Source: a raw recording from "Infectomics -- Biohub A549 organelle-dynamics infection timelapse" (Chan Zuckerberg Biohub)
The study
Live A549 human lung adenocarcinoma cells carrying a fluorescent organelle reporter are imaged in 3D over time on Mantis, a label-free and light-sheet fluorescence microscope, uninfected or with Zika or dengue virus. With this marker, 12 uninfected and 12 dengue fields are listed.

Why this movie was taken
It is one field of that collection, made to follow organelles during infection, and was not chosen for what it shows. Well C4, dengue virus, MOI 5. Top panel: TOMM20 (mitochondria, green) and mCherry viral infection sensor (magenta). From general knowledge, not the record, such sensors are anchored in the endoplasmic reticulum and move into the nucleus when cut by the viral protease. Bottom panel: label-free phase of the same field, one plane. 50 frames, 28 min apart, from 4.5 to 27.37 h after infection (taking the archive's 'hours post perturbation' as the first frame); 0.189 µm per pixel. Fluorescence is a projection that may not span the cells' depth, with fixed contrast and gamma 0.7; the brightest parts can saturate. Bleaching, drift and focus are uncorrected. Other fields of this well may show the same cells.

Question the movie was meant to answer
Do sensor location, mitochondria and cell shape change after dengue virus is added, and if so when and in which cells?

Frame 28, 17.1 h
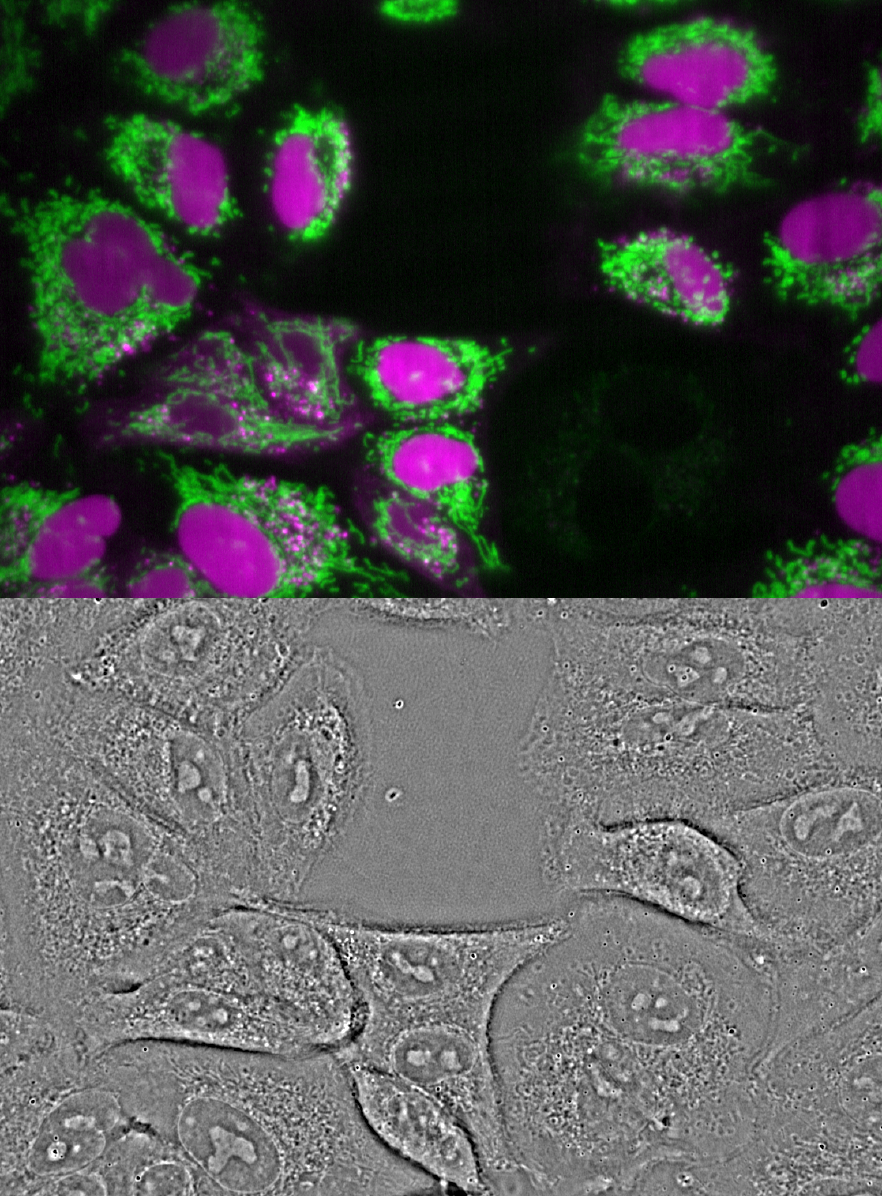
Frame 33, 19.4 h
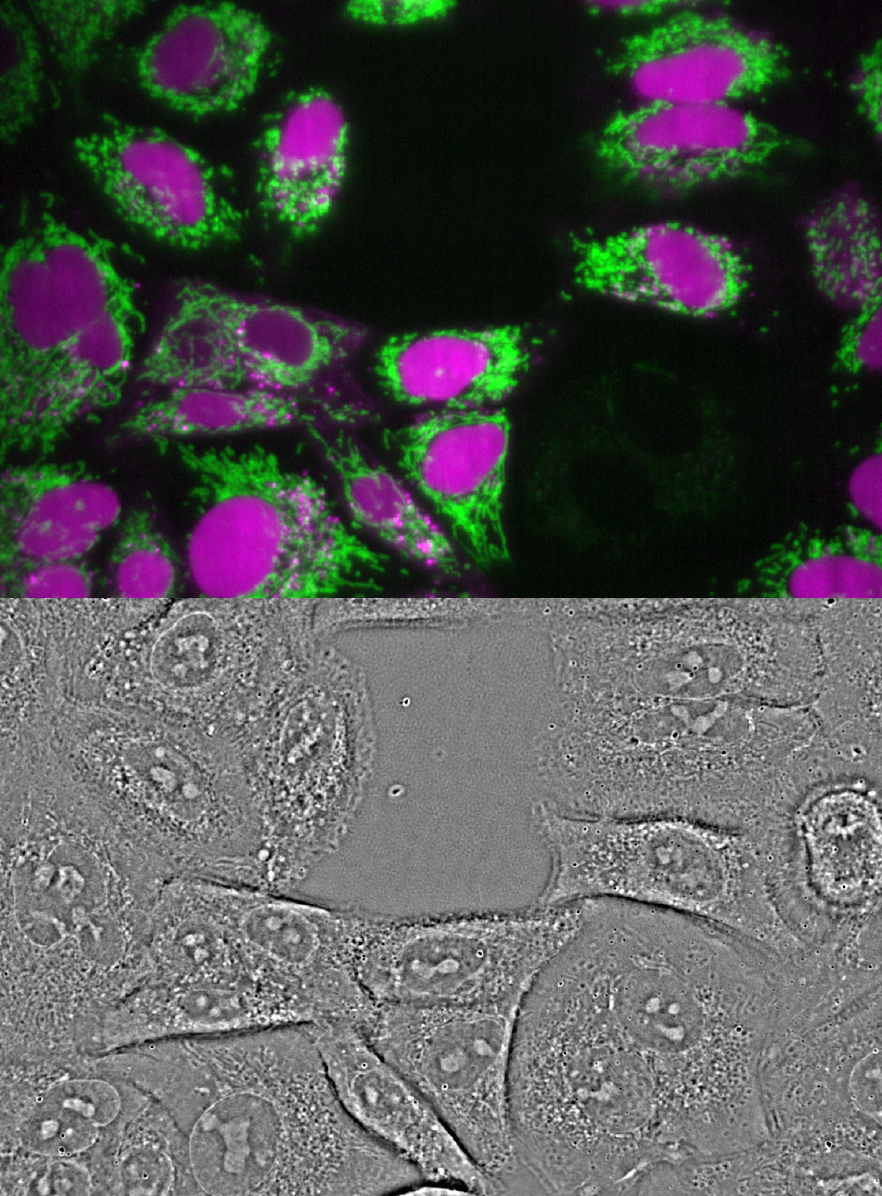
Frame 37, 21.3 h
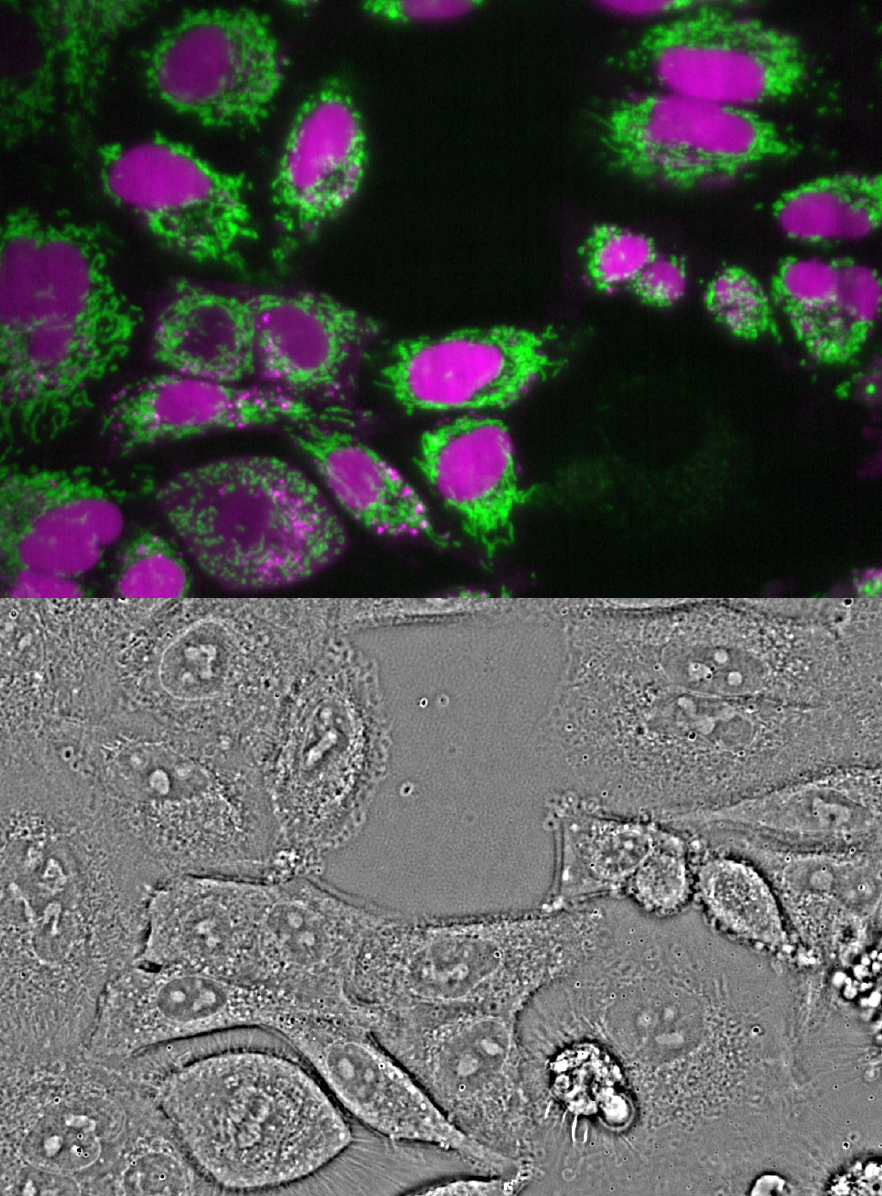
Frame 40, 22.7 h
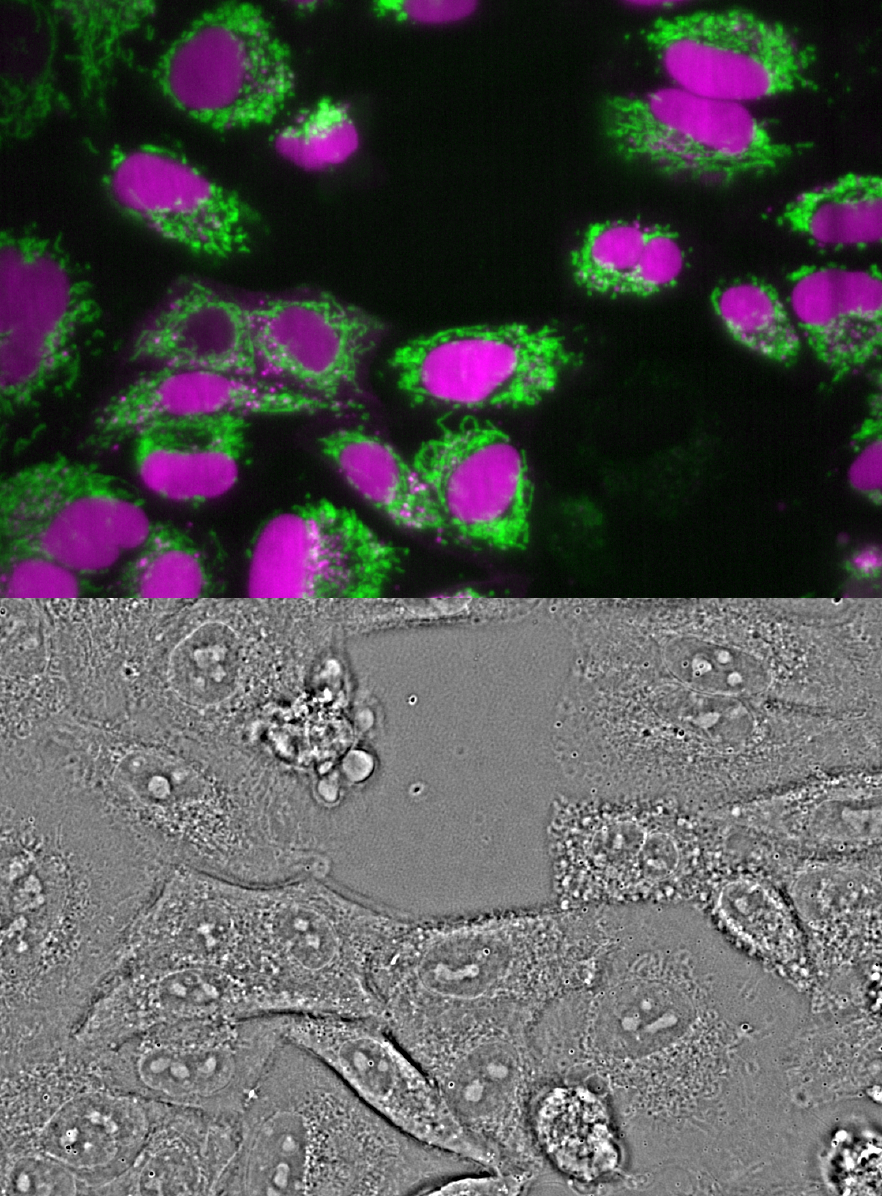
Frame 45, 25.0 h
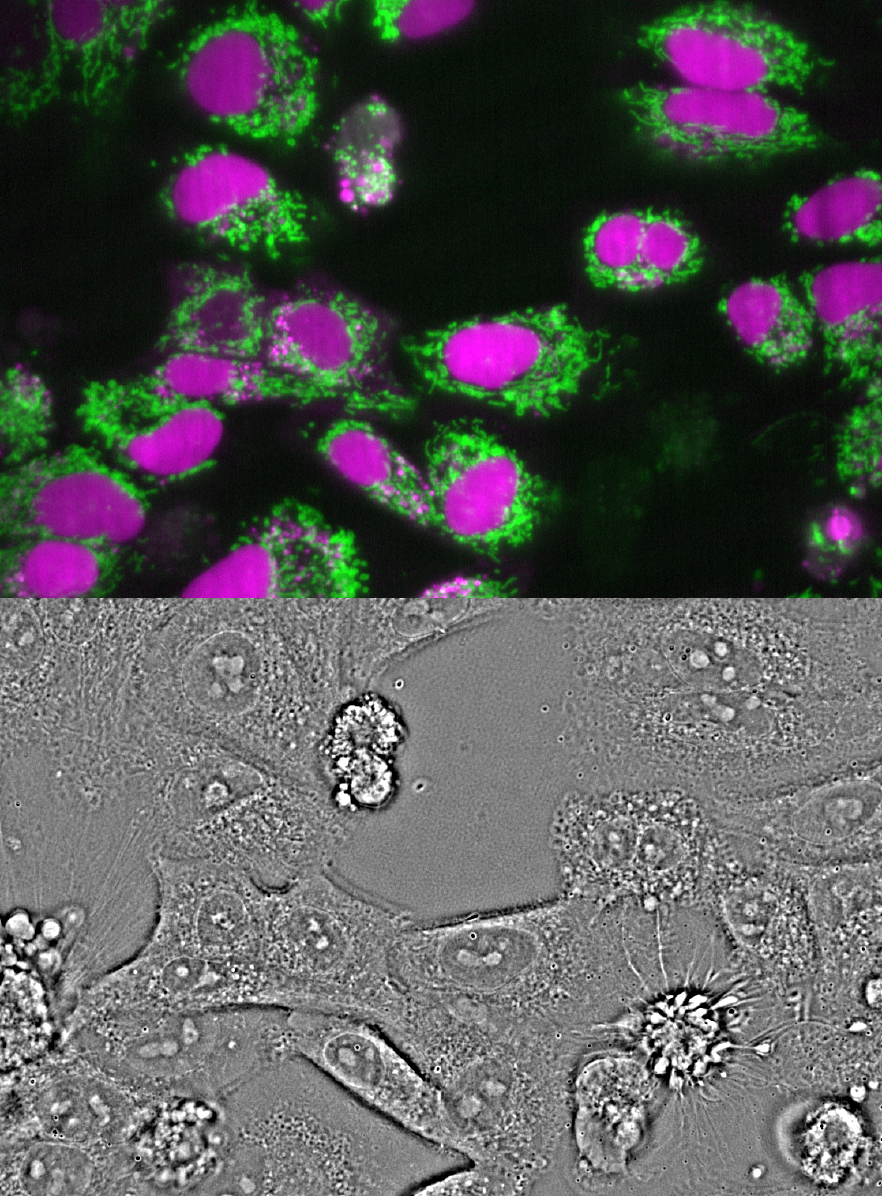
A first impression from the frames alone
Sister cells from one mother diverge in sensor release and stay different for over 12 h. Seen: one dark-nucleus mother divides. From about 18 h one daughter's nucleus fills with mCherry, while the other's remains dim to 27.4 h, at most matching its cytoplasm, although the two touch and share the same surroundings. Known: virus entered hours before this division, and flavivirus RNA replicates in discrete ER-bound sites that can be few early on. Inference: the few replication sites or incoming genomes may have been split unequally at mitosis, one daughter may have been infected only after birth, or one may restrain replication better. Other sister pairs here, such as the two below the gap, load together, which makes this pair informative.

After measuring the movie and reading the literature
Dengue sensor lights up sister cells hours apart
In one of the seven sister pairs that could be compared, one daughter's dengue sensor moved into its nucleus about four to five hours after birth, while the touching sister followed roughly four to eight hours later and was still 2.4 to 3 times dimmer when filming ended.

The cause of this difference is untested: the movie carries no marker of virus, and the 3D stack that would settle depth effects was not available.

What is seen is one pair. A cell whose nucleus looks dark rounds up at 14.3 h and is in two at 14.8 h. Both daughters have nuclei with nucleoli in phase and stay in contact. The right nucleus leaves its baseline of about 14-16 at roughly 18.5-19.5 h and reaches 52. The left stays mostly at 10-13 until about 22.7 h. From 20.8 h the right is 2.4-3.0 times brighter.

The first reader's statement that the left nucleus at most matches its cytoplasm is wrong. After about 23 h it climbs to 18-19 while its cytoplasm stays at 8-10. It is late by about 4-8 h, depending on the baseline chosen. Its final level overlaps the upper tail of a crude uninfected mask, so this late rise rests on the cell's own history.

Among seven usable pairs in three fields of one well, this is the only one with a lasting ratio above 2. The other six had maximum ratios of 1.02 to 1.63, and one of these could be followed for under two hours. Four of the six were already filling (23 or more) within an hour of birth, so their mothers may have begun protease activity before dividing; they are weak comparators. Mothers were judged by eye, pairs were hand-picked, and fields of one well may share cells. An eighth pair left view. A ninth, apparently striking, was an abnormal division in which the dark partner has no visible nucleus. Such cases would inflate any count of divergent sisters.

Evidence against a simple viral reading: the right daughter had two to three times the punctate mCherry and 1.4-1.6 times the total red at birth, and cytoplasmic ratios later ranged 1.0-1.8. Sensor dose may thus supply part of the gap. The two nuclei were nearly equal at frames 28-30, when the left was overlapped. Projection through a limited depth could dim the left nucleus, though both are outlined for the last 15 frames.

Unequal partition, later infection and host differences all fit. I favour ordinary variation in infection timing. Per-cell timing of a dengue-protease reporter is published (PMC9640912), and single-cell infection variability is reviewed (PMC8402812). A short search found no sister-cell comparison for such a sensor. Many normal divisions of dark-nucleus mothers, compared with unrelated neighbours and ending with viral RNA and NS3 staining, would decide it.

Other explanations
1. Independent or later infection of a daughter, about 30%. For: mother's nucleus looked dark (by eye), and releases are hours apart. Against: nothing decisive; not testable here.
2. Unequal viral genomes or replication sites at mitosis, about 20%. For: mCherry vesicles were unequal at birth. Against: these are sensor, not virus; 6 of 6 other usable pairs did not diverge as much.
3. Similar viral load but different host state or chance in replication, about 30%. Not testable here.
4. Sensor dose alone, about 12%. For: 1.4-1.6 times more total red at birth. Against: N/C and lag also differ.
5. Depth, focus, overlap or projection, about 8%. For: left nucleus blurred and overlapped before frame 34; a slab missing part of a nucleus would dim it. Against: from frame 36 both nuclei are outlined in fluorescence and phase and the ratio holds for 15 frames. Needs the 3D stack.
Spill from bright neighbours into the left nucleus is disfavoured: signal outside the nucleus stays 8-10 (measured on the up/left side, away from the bright neighbours, so not a complete test).

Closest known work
Nearest opened: PMC9640912 (keyword passages): ER-anchored reporter released to the nucleus by dengue protease, time-lapse of U2OS cells, translocation from about 8 h, mock flat, per-cell half-maximum times. Same: kind of assay, per-cell timing. Differs: cell line; the passages read do not mention sisters or division. What is left as new is only one measured divergent sister pair.
PMC8402812 (keyword passages): review of single-cell infection variability, covering dengue and Zika, naming cell state and cell cycle among sources. Differs: no sister comparison in passages read.
PMC8100109 (search abstract, not opened): single-cell poliovirus replication dynamics; no sister pairs in the abstract.
PMC10127671 (search abstract, not opened): hepatitis B capsid relocation through cell division; DNA virus, different question.

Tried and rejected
Apparent stronger repeat in C4_002000 (division at frame 9; one daughter very bright, one dark to the end): rejected, because the bright daughter has two or more nuclei or lobes and no nucleus is visible in the dark one, apparently a failed mitosis leaving an anucleate cell. 
Pair born at frame 16 in C4_000001: excluded, as one sister leaves view. Its ratio read 1.7-2.3 at frames 16-18 and 1.04 at frames 19-20, too short and noisy to count. 
Automated dim-area mask is a population baseline only, since it includes non-nuclear areas. 
Errors in my first draft, corrected here: cytoplasmic sensor ratio (1.0-1.8, not 1.1-1.5), equal nuclear sizes (not measured), and a neighbour called an aunt (relation not shown).

